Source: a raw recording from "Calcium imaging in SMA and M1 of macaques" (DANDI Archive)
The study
The authors expressed the calcium indicator GCaMP6f with AAVs, preferentially in projection neurons, in deep layers of the supplementary motor area (SMA) or primary motor cortex (M1) of four rhesus macaques. They imaged through implanted gradient-index lenses with a head-mounted one-photon miniscope, at rest or during reaches to touchscreen targets for reward, to compare activity between conditions and test for synchrony and sequences.

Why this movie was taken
It is one of many recordings in that collection. Awake female macaque Q, 5 years old, SMA, arm-reaching session; reach times are not in the file. GCaMP6f brightens as calcium rises with firing. Left: raw fluorescence, mostly out-of-focus glow. Right: same field, local dF/F above each pixel's 25th percentile in this clip, diffuse background removed, fixed scale 0 (black) to +2.4% (white); active neurons appear as bright spots, fine speckle is noise, and tissue movement can outline vessels or steady spots. 200 frames, 0 to 59.7 s, about 0.3 s apart, each averaging three raw frames (10 Hz), so faster changes are blurred. The excerpt was placed around one randomly chosen event from the authors' table; its time and position are not given. No motion or bleaching correction by the clip's makers unless stated; spatial scale not recorded; the picture may be rotated or mirrored.

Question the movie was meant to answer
Which spots, if any, change in brightness during the task session, when and where, and are any changes separate or together?

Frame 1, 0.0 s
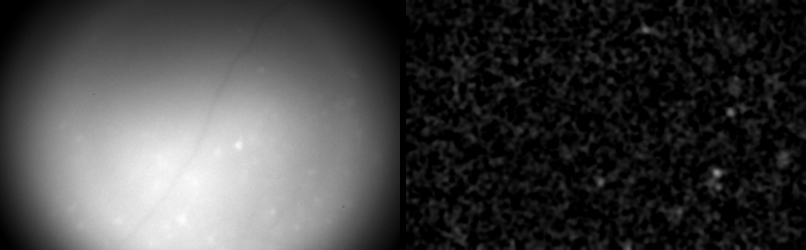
The field is a patch of supplementary motor area, where deep-layer neurons, preferentially projection cells, carry GCaMP6f. Layer 5 and 6 projection cells link SMA with motor cortex, striatum, thalamus, brainstem and spinal cord, and SMA helps prepare and sequence movements. When such a cell fires, voltage-gated channels admit calcium, GCaMP6f binds it and brightens within tens to hundreds of milliseconds, then dims over several hundred milliseconds or longer as calcium is pumped out. The recording tests whether cells do this singly or together while the monkey performs reaches.

At the start, activity looks sparse. In the raw view, a blood vessel absorbs light as a thin shadow across the glow of out-of-focus tissue, and compact spots are probably labelled somata. The brightest soma, beside the vessel, shows no clear dF/F rise, so its brightness probably reflects expression, depth or resting calcium. Two close spots and another nearby, on the same side of the vessel, are modestly raised; at least some match faint raw spots, so they are likely active neurons. A broader patch toward the lens edge could be a defocused cell or neuropil. One frame cannot show whether calcium is rising or falling, or exclude small tissue shifts.

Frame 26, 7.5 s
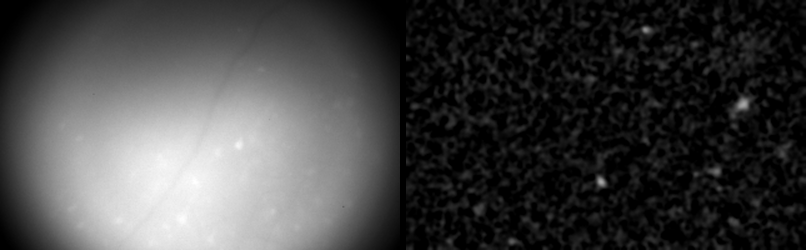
Several neurons now show calcium transients, and the first ones overlap. Between 0.6 and 0.9 s one cell on each side of the vessel brightened sharply, the two well apart, while the close pair, raised from the start, held its signal until about 1.2 s and a cell at the bottom border was weakly raised. All were fading by 2.4 s and nearly back to background by 3.6 s, as expected if short bursts let calcium in and pumps then cleared it. One overlap could be chance and does not show shared input.

Later activity was more scattered. A cell near the lower lens edge flashed at 2.1 s and again at 5.7 s. Another, beside the isolated spot noted at the start but distinct from it, rose by 5.1 s, was brightest near 6.3 s and remains partly raised, so it probably fired longer. Near 7 s the upper cell of the close pair and the lower burster flickered together, weakly. A cell next to the vessel has been raised throughout and climbed smoothly to about 6.3 s, suggesting sustained firing rather than one burst. The persistent spot in the dim upper field is less certain, lacking a clear raw soma. Tissue shift stays under a quarter of a pixel and the vessel is not outlined, so movement is an unlikely cause of the local rises.

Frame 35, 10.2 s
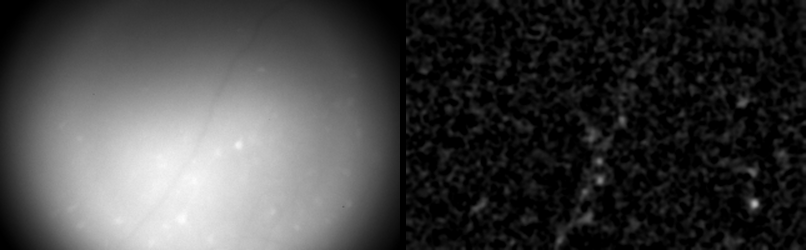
A loose cluster of neurons became active between 7.8 and 8.4 s, as earlier transients waned. The cell near the lower lens edge that had flashed twice before now jumped to a strong calcium peak at 8.4 s, stayed bright through 9.6 s and was dimming by 10.2 s, suggesting a burst followed by continued firing or slow calcium clearance. The cell across the vessel that burst at 0.9 s rose again, more weakly, peaking at 8.1 s and mostly faded by 10.2 s. A bright soma on the lower vessel's near side also stepped up at 8.1 s and has held a modest plateau since. Their overlap could reflect shared input, but one coincidence cannot show it. The previous lens-edge responder decayed meanwhile, and the upper-field spot faded between 8.7 and 10.2 s, making steady background a poorer explanation for it.

From 8.7 s a beaded line appears and by 10.2 s reaches upward along part of the vessel's course. In the lower field it runs beside the vessel rather than on its centre, with beads that keep their places, and the tissue shift over these seconds is about a tenth of a pixel, so displacement is a weak explanation. A beaded dendrite or axon filling with calcium is plausible; a change in the vessel's calibre remains possible higher up, where the two nearly coincide. The vessel-side cell active from the start is one of the spots along it.

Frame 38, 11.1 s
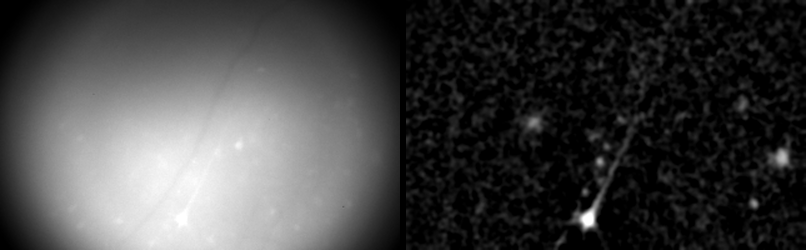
A pyramidal neuron has just fired what is probably a strong burst, and calcium now reveals its shape. Its soma, already a bright raw spot, had been modestly raised since 8.1 s; it rose again at 10.8 s and by 11.1 s is saturated in dF/F, with short stubs that may be basal dendrites. A long, straight process, probably its apical dendrite, lit up only with this larger rise. It is also faintly visible in raw fluorescence, and runs beside the vessel, not along it, so movement is a poor explanation. In mouse layer 5 cells, high-frequency somatic bursts or strong tuft input couple soma and apical dendrite, whereas low-frequency backpropagating spikes fade with distance (PMC6974354), which would fit a dendrite silent during the earlier plateau and bright now; at 0.3 s per frame, the direction of spread cannot be seen.

Two distant neurons rose around the same time: the broad patch at the lens edge noted at the start, from 10.5 s, and a softer, probably defocused one across the vessel from 10.8 s. This staggered overlap could reflect shared drive or chance. The earlier edge responder kept fading. Several beads of the line that appeared at 8.7 s persist separate from the dendrite, so they are not segments of it, and some may be cells.

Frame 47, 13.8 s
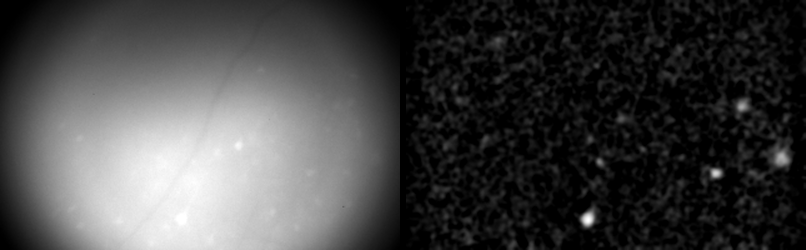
The pyramidal neuron's calcium peaked around 11.4 s and then fell, with its dendrites going dark well before its soma. At the peak the apical dendrite showed its longest visible extent, and the short basal stubs were clearest. By 12.0 s the far apical segment was fading, by 12.6 s only the part near the soma remained clear, and by 13.8 s just the soma was bright. Thin processes have more membrane per volume, which speeds calcium clearance in fine processes of neocortical pyramidal cells (PMC2034355), so pumps probably clear them faster here too. Weaker distal signals also sink into noise sooner, so this retreat need not mean calcium moved toward the soma. Somatic saturation hides its early decline, and further spikes could have prolonged its signal. The beaded line beside the vessel faded over the same seconds.

Other neurons kept their own timing. The soft cell across the vessel was gone by 12.0 s, while the lens-edge neuron stayed raised. The cell toward the lens edge that had peaked near 6.3 s strengthened again from 12.6 s, and the upper cell of the close pair, active at the start, jumped between 13.2 and 13.8 s, after the pyramidal burst. These staggered onsets argue against one field-wide synchronous event.

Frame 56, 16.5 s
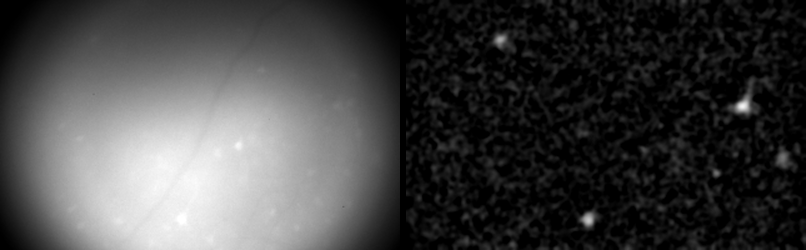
A second neuron has just fired a burst that reveals a dendrite. This cell, the one toward the lens edge that peaked near 6.3 s, had risen again to about 14.1 s and was fading until 15.9 s, then rebounded at 16.2 s. By 16.5 s its soma was bright, with a straight process on one side. It is probably another pyramidal cell, and renewed spiking reloaded its soma before spikes invading the apical dendrite, or dendritic calcium entry, made that branch visible. Its soma was about as bright near 6.3 s with only a short stub, so somatic brightness alone does not decide whether the dendrite shows; burst frequency or local dendritic entry may.

Earlier in the interval several neurons rose within about a second of each other. The upper cell of the close pair led at 13.5 to 13.8 s and peaked at 14.4 s; a neuron in the dim upper field jumped to its peak by 14.4 s, as the second pyramidal cell passed its first small peak; and the bottom-border cell rose between 14.1 and 14.7 s. The out-of-focus glow crested at 14.4 s. Shared drive is possible, though the onsets are staggered and other cells stayed out.

The upper-field neuron then decayed slowly, still raised at 16.5 s, marking it as an active cell. The close-pair cell has nearly cleared, while the first pyramidal soma and the outer lens-edge cell decline more slowly.

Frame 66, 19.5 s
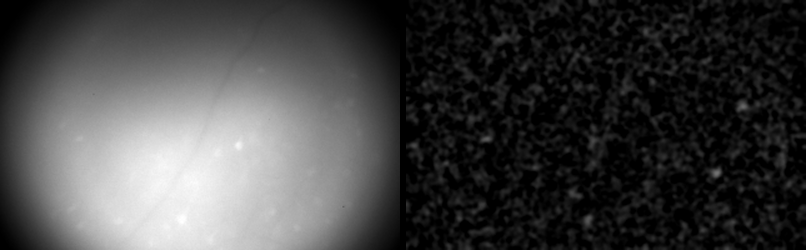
The active neurons are now clearing calcium, and this part of SMA is nearly quiet, with no new strong burst in this interval. The second pyramidal cell repeats the first one's pattern: its apical process had dimmed within a frame or two, leaving a short stub by 17.1 s, while its soma faded gradually and is still faintly raised at 19.5 s. Seeing this in two cells fits faster calcium clearance in thin dendrites, although weaker dendritic signals also reach noise sooner.

The first pyramidal soma is still faintly raised at 19.5 s, eight seconds after its peak. That is long for GCaMP6f: in a slice preparation its decay slowed only about 1.7-fold from one spike to ten and stayed near a tenth of a second (PMC12045362). Low-rate firing or unusually slow calcium clearance probably sustained the soma. The upper-field neuron and outer lens-edge cell also sank close to background by 19.5 s.

The upper cell of the close pair, fully cleared by 17.7 s, brightened abruptly at 19.2 s and is already dimmer, so it probably fired a short burst. A weak spot appeared at a raw soma across the vessel and may reflect a few spikes. The vessel itself turned faintly brighter at 19.5 s without a matching tissue shift, so a change in its calibre or blood content is likelier than movement.

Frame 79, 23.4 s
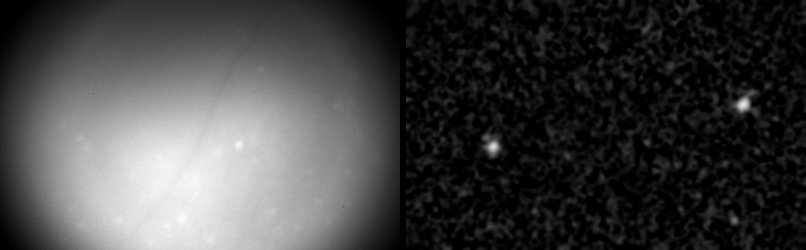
The quiet spell ended with three widely separated neurons bursting one after another. A cell near the lower lens edge, the one that burst at 0.9 s, went first, jumping between 19.5 and 20.1 s with a short process briefly visible, then decaying slowly and still faintly raised at 23.4 s. The other 0.9 s burster, across the vessel, rose weakly in the same half second and cleared by about 20.7 s. In a close pair elsewhere across the vessel, one cell fired a first transient at 21.0 s, cleared most of it by 21.9 s, then surged between 22.2 and 22.8 s, briefly showing short stubs that may be proximal dendrites; it is already dimming. Its immediate neighbour, a separate raw spot, stayed weak, so the pair is not simply firing as a unit.

The second pyramidal cell, on the opposite side of the vessel, had sunk to background by 21.9 s and brightened abruptly by 23.4 s, again with a short process, seven seconds after its last burst. The last two onsets are about half a second apart, too far for tight synchrony. They could be successive steps of a sequence, but one occurrence cannot separate that from chance. The vessel is faintly brighter through much of this interval, but tissue shift stays near a quarter of a pixel or less, so movement is an unlikely cause of rises this large and local.

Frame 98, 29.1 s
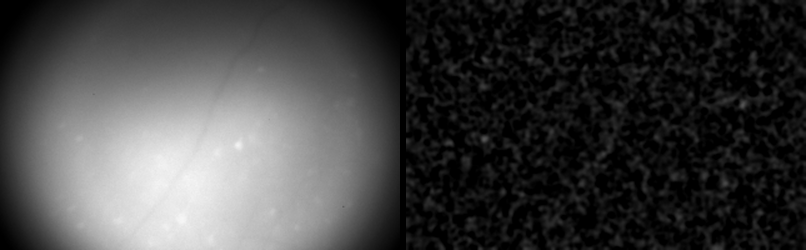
The system is returning to quiet after a brief, nearly concurrent episode in three neurons. The lower cell toward the lens edge, which burst near 20 s, rose first, between 25.2 and 25.8 s; the upper cell, the member of the early close pair that fired near 14 and 19 s, and the bottom-border cell followed within about 0.3 s, both peaking near 26.1 to 26.4 s. All were fading by 27.3 s and mostly gone by 28.2 s, suggesting short bursts. The vessel was hardly outlined at their onset and the tissue shift was small, so movement is unlikely. Shared input is now more plausible than one overlap would make it: the upper and bottom-border cells also rose within a second of each other near 14 s, and all three were raised together at 0.9 s. Other neurons did not join.

The earlier bursts cleared at different rates. The surging member of the pair across the vessel was near background by 26.4 s, whereas the second pyramidal cell declined steadily and is barely visible at 29.1 s, so residual firing or slower extrusion probably prolonged its signal. The pair's weaker neighbour is faintly raised now, close to noise.

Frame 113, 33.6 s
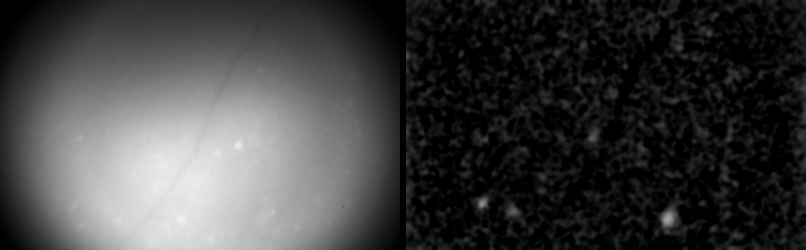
Firing has resumed as a staggered series in this part of SMA rather than one common burst. A neuron in the lower field began loading calcium by 30.0 s, peaked near 30.6 s and has declined gradually since, with a weak remnant at 33.6 s. The single fast rise and roughly three-second decay fit one burst followed by extrusion, perhaps slowed by a few later spikes.

More neurons joined as it cleared. A distant cell across the vessel fired a first, modest transient at 32.4 s, largely lost it by 33.0 s, then rose again to become the field's brightest signal at 33.6 s. The first cell's neighbour, which had burst at 0.9 and 8.1 s, rose at 33.0 s and peaked at 33.3 s. The distant cell's second rise overlaps the neighbour's within about 0.6 s, but it had already fired alone, so shared input is not needed to explain the overlap.

A vessel-side spot appeared at 31.8 s and has held a modest plateau. It lies beside the vessel, not on it. The vessel itself has been darker than its baseline since about 29.5 s, with little tissue shift, so it probably dilated or filled with more blood and absorbed more light. That could shade its surroundings but would not light a compact spot.

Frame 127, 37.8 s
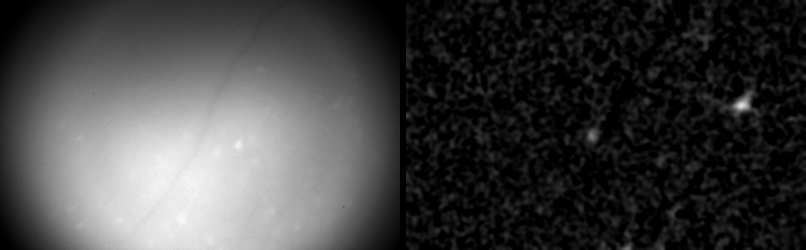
The neurons are still firing one after another. The distant cell across the vessel cleared its calcium gradually, still faint at 35.7 s and gone by 36.3 s. The two lower-field neighbours also ran down to near background, one by about 34.2 s and the other, the later to fire, by about 35.1 s. Each continues its earlier smooth decline, so clearance after brief firing explains them. The tissue shift was largest around 34.5 s, yet only about a quarter of a pixel.

The vessel-side spot now looks like a neuron, so vessel movement is a weaker explanation for it than I suggested: from its plateau it jumped at 34.5 s, dipped, surged again to its peak at 35.7 s, then faded over two to three seconds. The repeated fast rise and slow fall suggest successive bursts adding calcium before the last had cleared. Its faint extension at the peak may be a dendrite, though it runs roughly with the vessel.

As this cell faded, the second pyramidal cell, across the vessel toward the lens edge, jumped from background at 37.2 s to a strong signal at 37.8 s, with short stubs, probably proximal dendrites loaded by a burst. This is its first burst since 23.4 s. The two cells' onsets are about two seconds apart, so they are not synchronous.

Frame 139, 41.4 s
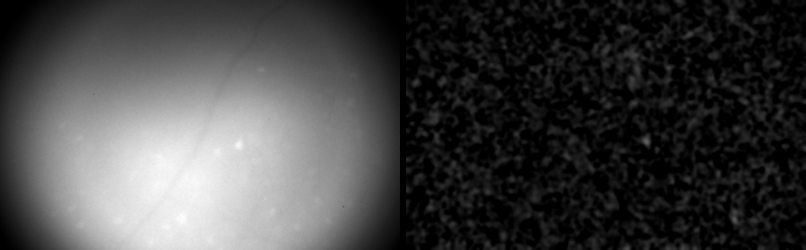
The group of three that fired near 26 s fired together again, and this part of SMA then returned almost to quiet. The bottom-border cell began at 37.8 s and surged by 38.4 s, briefly showing a process; the lower cell toward the lens edge rose at 38.1 s and the upper one at 38.4 s. A soft spot on the vessel-side spot's side of the vessel also rose by 38.4 s, and the out-of-focus glow climbed across the whole field over the same steps. A second joint rise of the same three cells makes shared drive more plausible than chance overlap. The second pyramidal cell began slightly earlier, at 37.5 s, and many cells stayed silent.

The upper cell and the soft spot had almost gone by 39.0 s, suggesting a few spikes. The lower cell rose again to its peak at 39.3 s, in the same frame as a quiet neuron far across the vessel, and then cleared over about two seconds. The second pyramidal cell's process was lost by 39.0 s while its soma lingered to about 40.2 s, repeating the earlier dendrite-first decline.

The field's brightest raw soma looks faintly raised at 41.4 s, but one edge only, and its signal follows the small tissue shifts through the clip so far, so movement explains it better than firing.

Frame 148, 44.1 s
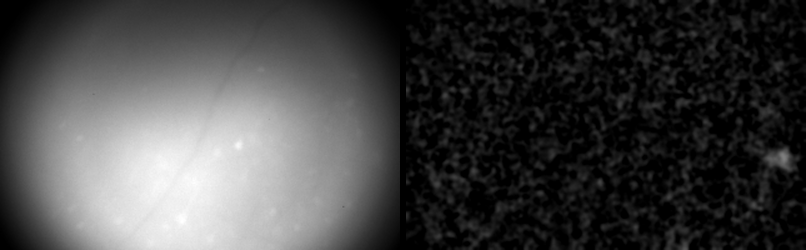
This part of SMA stayed nearly silent for about two seconds, until calcium rose in one patch near the lens edge, far across the vessel. The faint rim on the brightest raw soma was lost by 42.0 s as the tissue settled, so it leaves no evidence that this cell fired.

The edge patch was absent at 43.2 s, faint at 43.5 s, clear by 43.8 s and stronger at 44.1 s, so calcium is probably still accumulating during continued firing. It lies where the broad edge cell was raised at the start and peaked near 11.4 s, so the same source has become active again after more than 20 s at background. It is broader and softer than other somata and has no distinct raw counterpart, so it is probably a defocused neuron, or overlapping cells or neuropil. A faint extension on one side could be a process, but it is close to noise. Tissue shift is below a tenth of a pixel, so movement is a weak explanation.

A thin, beaded line reached up from the bottom border at 43.8 s and was gone at 44.1 s. It runs roughly parallel to the first pyramidal cell's apical dendrite and there was almost no tissue shift, so a dendrite of a cell at or below the border is the likelier reading. A one-frame signal is still weak evidence of firing.

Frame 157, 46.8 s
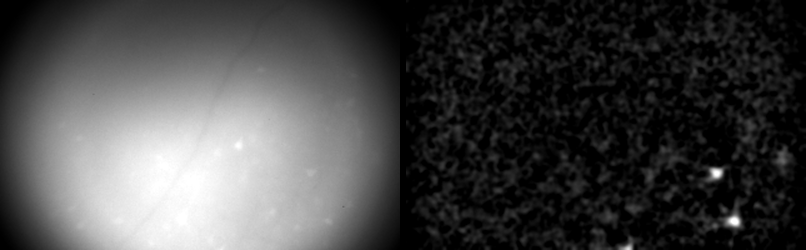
Three neurons have just fired strong bursts nearly together. Two lie toward the lens edge, on the same side of the vessel, and the third at the cropped bottom border. All were at background at 46.2 s and part-way up at 46.5 s; at 46.8 s the two edge cells are near the top of the dF/F scale, each over a compact raw spot. Short stubs, probably proximal dendrites, are visible, and the lower cell sends one toward the upper cell. These are the same three cells that rose together near 26 and 38 s, now more strongly, so a common input that repeatedly recruits this group is a better explanation than chance. Even so, 0.3 s per frame is too coarse to show synchronous spikes or to say whether one cell drives another.

The raw glow crests at 46.8 s as well, as it did near 14 and 38 s when members of this group fired. It brightens by a similar fraction on both sides of the vessel, so it could be neuropil and defocused cells active across a wider area, or a global change in light, focus or blood; the vessel is not outlined in dF/F, and the field's brightest steady soma shows no matching jump, so a focus change does not explain the bursts.

The broad edge patch behaved separately: it peaked around 44.4 to 45.0 s, then weakened slowly and is still faint. Its smooth, lasting decay supports calcium activity over movement.

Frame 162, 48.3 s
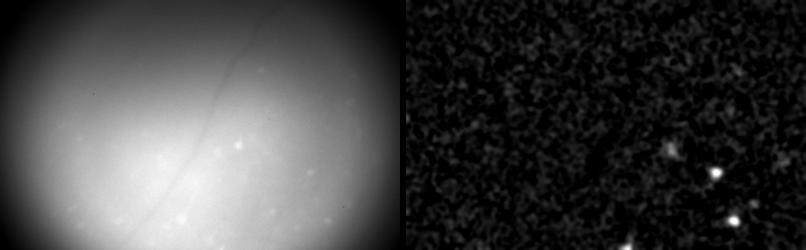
The two strongly bursting edge neurons still hold high somatic calcium, while their processes have faded. The upper cell peaked in visible extent at 47.1 s, when a thin process, probably a dendrite, curved away from the vessel and a second reached toward a soft patch on its vessel-facing side. Both were lost by 47.4 s, and the lower cell's stub shrank more gradually. Both somata remain near saturation at 48.3 s, which hides any early decline and whether further spikes sustain them. This again fits faster dendritic clearance, with weak distal signal sinking into noise sooner.

The bottom-border cell also stays bright, so all three outlasted their shared onset, unlike the same group's brief episode near 26 s. The raw glow has eased back since 46.8 s and is near its earlier level while the somata are still bright, so it does not simply copy their calcium.

The soft patch first showed at 47.1 s, at the end of the upper cell's process, dimmed, and strengthened from 48.0 s after that process had gone. It is probably a defocused neuron, though part of the upper cell's arbor is possible. A small spot beside the lower cell, the lower-edge neuron that burst at 8.4 s, has been weakly raised on and off since 45.9 s, and the broad edge patch has almost cleared.

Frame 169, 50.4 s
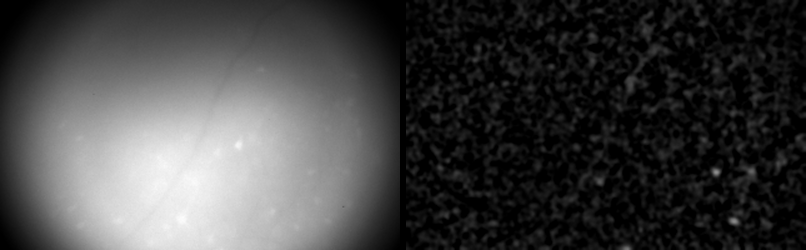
The three neurons that burst together near 46.8 s are now clearing calcium, and none shows a new strong burst. The two edge somata came out of saturation by about 48.9 to 49.2 s and declined smoothly side by side; both are still weakly raised at 50.4 s, the lower slightly brighter until the last frames. The bottom-border cell fell alongside them, a little dimmer, and it too is still weakly raised. This steady fall over a few seconds fits pumps and exchangers outpacing calcium entry after firing slowed or stopped, though a few late spikes could have stretched it. Parallel decay mostly reflects shared indicator and clearance kinetics, so it adds little to the case for shared input.

The softer patch nearer the vessel weakened from 48.6 s and is lost in noise at 50.4 s, so its late activity was brief.

From 50.1 s the vessel's upper course is faintly brighter, centred on the vessel itself and with a tissue shift below a tenth of a pixel, so a change in its calibre or blood content is likelier than movement. A weak spot near the lower vessel, at the vessel-side neuron active in the first ten seconds, and another beside the upper soma are too faint to count as secure new firing.

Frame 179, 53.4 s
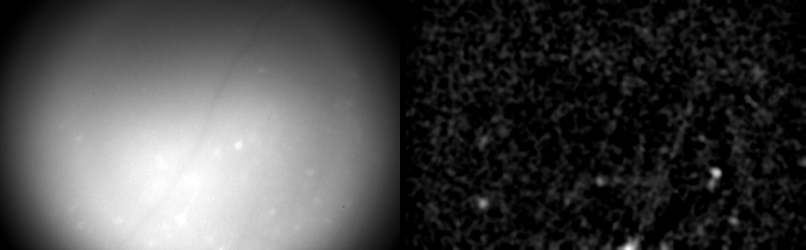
Calcium activity is resuming, first in one neuron and then in the group of three. The spot by the lower vessel, which I had called insecure, climbed from about 50 s to a peak near 52.5 s and is now fading. It overlies a raw spot, matches the vessel-side neuron that was raised through the first ten seconds, and again rose slowly, so sustained firing is likely. The vessel is faintly outlined over the same seconds, but far more weakly than the spot.

By 53.1 s the same three cells had brightened together for the fourth time. The upper edge soma and the bottom-border cell surged between 52.5 and 53.4 s; the lower edge cell, still raised from its last burst, roughly doubled its remaining signal and faded again at once. The glow rose with them, as at 38 and 46.8 s. Their unequal sizes suggest that whatever drives the group does not fix how strongly each cell fires.

A spot just below the upper soma rose separately at 51.0 s and again by 52.5 s, when that soma was dimmer, suggesting a close neighbour or a locally active dendrite. It is the lower member of the close pair seen at the start. Across the vessel, the neuron that burst at 0.9 s rose at 52.2 s, dipped and is rising again.

A faint diagonal band extends from the bottom-border cell, possibly a dendrite filling, although a dark flank leaves slight movement possible.

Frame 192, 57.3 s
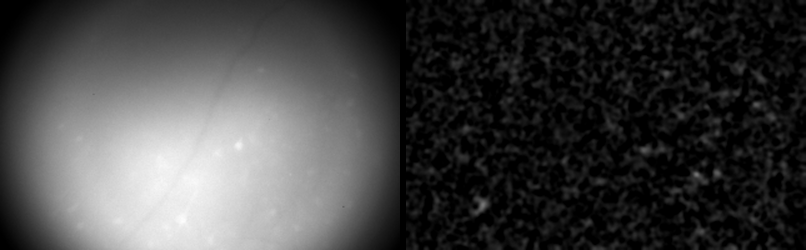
Calcium is falling back toward baseline after a burst in the bottom-border cell that revealed a long dendrite. At 53.7 s a straight process extended from this cell more than half-way up the field, well away from the vessel and nearly parallel to the first pyramidal cell's apical dendrite. It was thinner at 54.0 s and near noise by 54.9 s, while the cell at the border stayed bright until about 55.5 s and was gone by 56.1 s. It is probably a third pyramidal cell, and its dendrite again went dark before the soma. Tissue shift was about a tenth of a pixel, so movement cannot account for the line, although the vessel was faintly outlined too.

The neuron across the vessel kept loading after 53.4 s, peaked near 54.3 s with a short process that is probably a proximal dendrite, and cleared over about three seconds, leaving a weak remnant at 57.3 s. The upper edge soma faded from 53.4 to 54.6 s, then recovered almost to its earlier level at 55.5 s, as the glow crested again, so it probably fired a second burst; it is now near noise. The spot below it did not join that second rise, which makes a separate close neighbour likelier than a proximal dendrite. The lower edge cell cleared by about 55.5 s.

A weak spot beside the upper soma from 56.4 s is too faint to call a burst.

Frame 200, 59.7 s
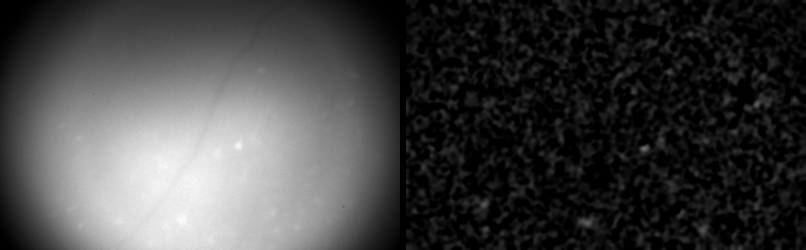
Two neurons show modest calcium rises as the clip ends, and neither matches the strongest bursts seen earlier. The neuron across the vessel, nearly cleared at 57.3 s, brightened again from 57.6 s, peaked at 57.9 s and then faded, probably after a few added spikes. The first pyramidal soma stepped up at 57.9 s, its first clear transient since its burst at 11.1 s, and is still weakly raised. A short, faint process along its apical dendrite's course showed at 57.9 s and was lost by about 58.5 s, again before the soma, so this is probably a smaller burst of the same cell. The onsets are about 0.3 s apart.

The field's brightest raw soma also looks faintly raised, most clearly at 58.8 s, but a dark edge flanks it and its signal follows the small tissue shifts across the clip, so movement explains it better than firing. A small spot toward the lens edge persisted until about 58.5 s, perhaps from weak firing, and then was lost in noise.

Across the clip, most neurons fired in their own staggered bursts with no field-wide synchrony, but one group of three, two cells toward the lens edge and one at the bottom border, rose together four times. Without reach times, none of this can be tied to movement.

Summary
Deep-layer SMA neurons, probably including pyramidal cells, admit calcium when they fire. GCaMP6f reports each burst as a fast rise and slower fall while pumps and exchangers clear calcium. Most neurons here were quiet most of the time and fired on their own schedule. A pyramidal cell, modestly raised from 8.1 s, burst at 11.1 s and revealed a probable apical dendrite; it fired again, weakly, at 57.9 s. A second, toward the lens edge, peaked near 6, 14, 16.5, 23.7 and 37.8 s. A third, at the bottom border, showed a long dendrite at 53.7 s. That border cell and two cells toward the lens edge formed the exception to independent firing: they rose together near 26, 38, 46.8 and 53 s, most strongly at 46.8 s.

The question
Many spots changed on both sides of the vessel, some separately and some together. Separate strong signals peaked at 8.4, 11.4, 22.8, 30.6 and 35.7 s in different cells. The three-cell group rose within about 0.6 s of one another four times; independently timed bursts in those cells would give about 0.15 such coincidences, and even allowing for picking the best trio of 14 cells, overlap this strong arose by chance in about 1 of 2,000 shuffles. Two of its members also rose within a second near 14 s. The out-of-focus glow crested near 14, 38, 46.8 and 53 s too. Two other recordings from this animal, one at rest and one during reaching, showed no such trio. No field-wide synchrony appeared. Tissue shift never exceeded about a quarter of a pixel; it explains the faint signal of the brightest raw soma but not the bursts. Frames 0.3 s apart and slow GCaMP6f decay cannot separate synchronous spikes from a fast sequence, and without reach times no event can be tied to movement.

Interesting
1. Dendrites dimmed before somata after bursts at 11.1, 16.5, 46.8 and 53.7 s. Thin processes may clear calcium faster, as higher surface-to-volume ratio does in fine processes elsewhere (PMC2034355), or weak signals may simply reach noise sooner. I am confident of the pattern, less of the cause. Faster two-photon imaging of soma and dendrite, compared as normalised decays, would test it.

2. Somatic tails differed: the first pyramidal soma stayed visible for about nine seconds after its peak, while some cells cleared within about one. Residual firing, burst size or calcium buffering could explain this. My confidence is moderate, because saturation hides peaks. Simultaneous electrophysiology and calcium imaging would separate these causes.

3. The recurring group suggests shared input, with each cell's response varying from event to event. The glow rose by a similar fraction across the field, so this group may be the visible part of wider network activity, or the glow may reflect light, focus or blood; the vessel's own brightening and darkening (dark from 29.5 to 39 s, bright from 50 to 57 s) followed a different course. Confidence is fairly high that the three cells co-activate here, and low on the cause. Full sessions aligned to reaches would test whether each episode is one reach.

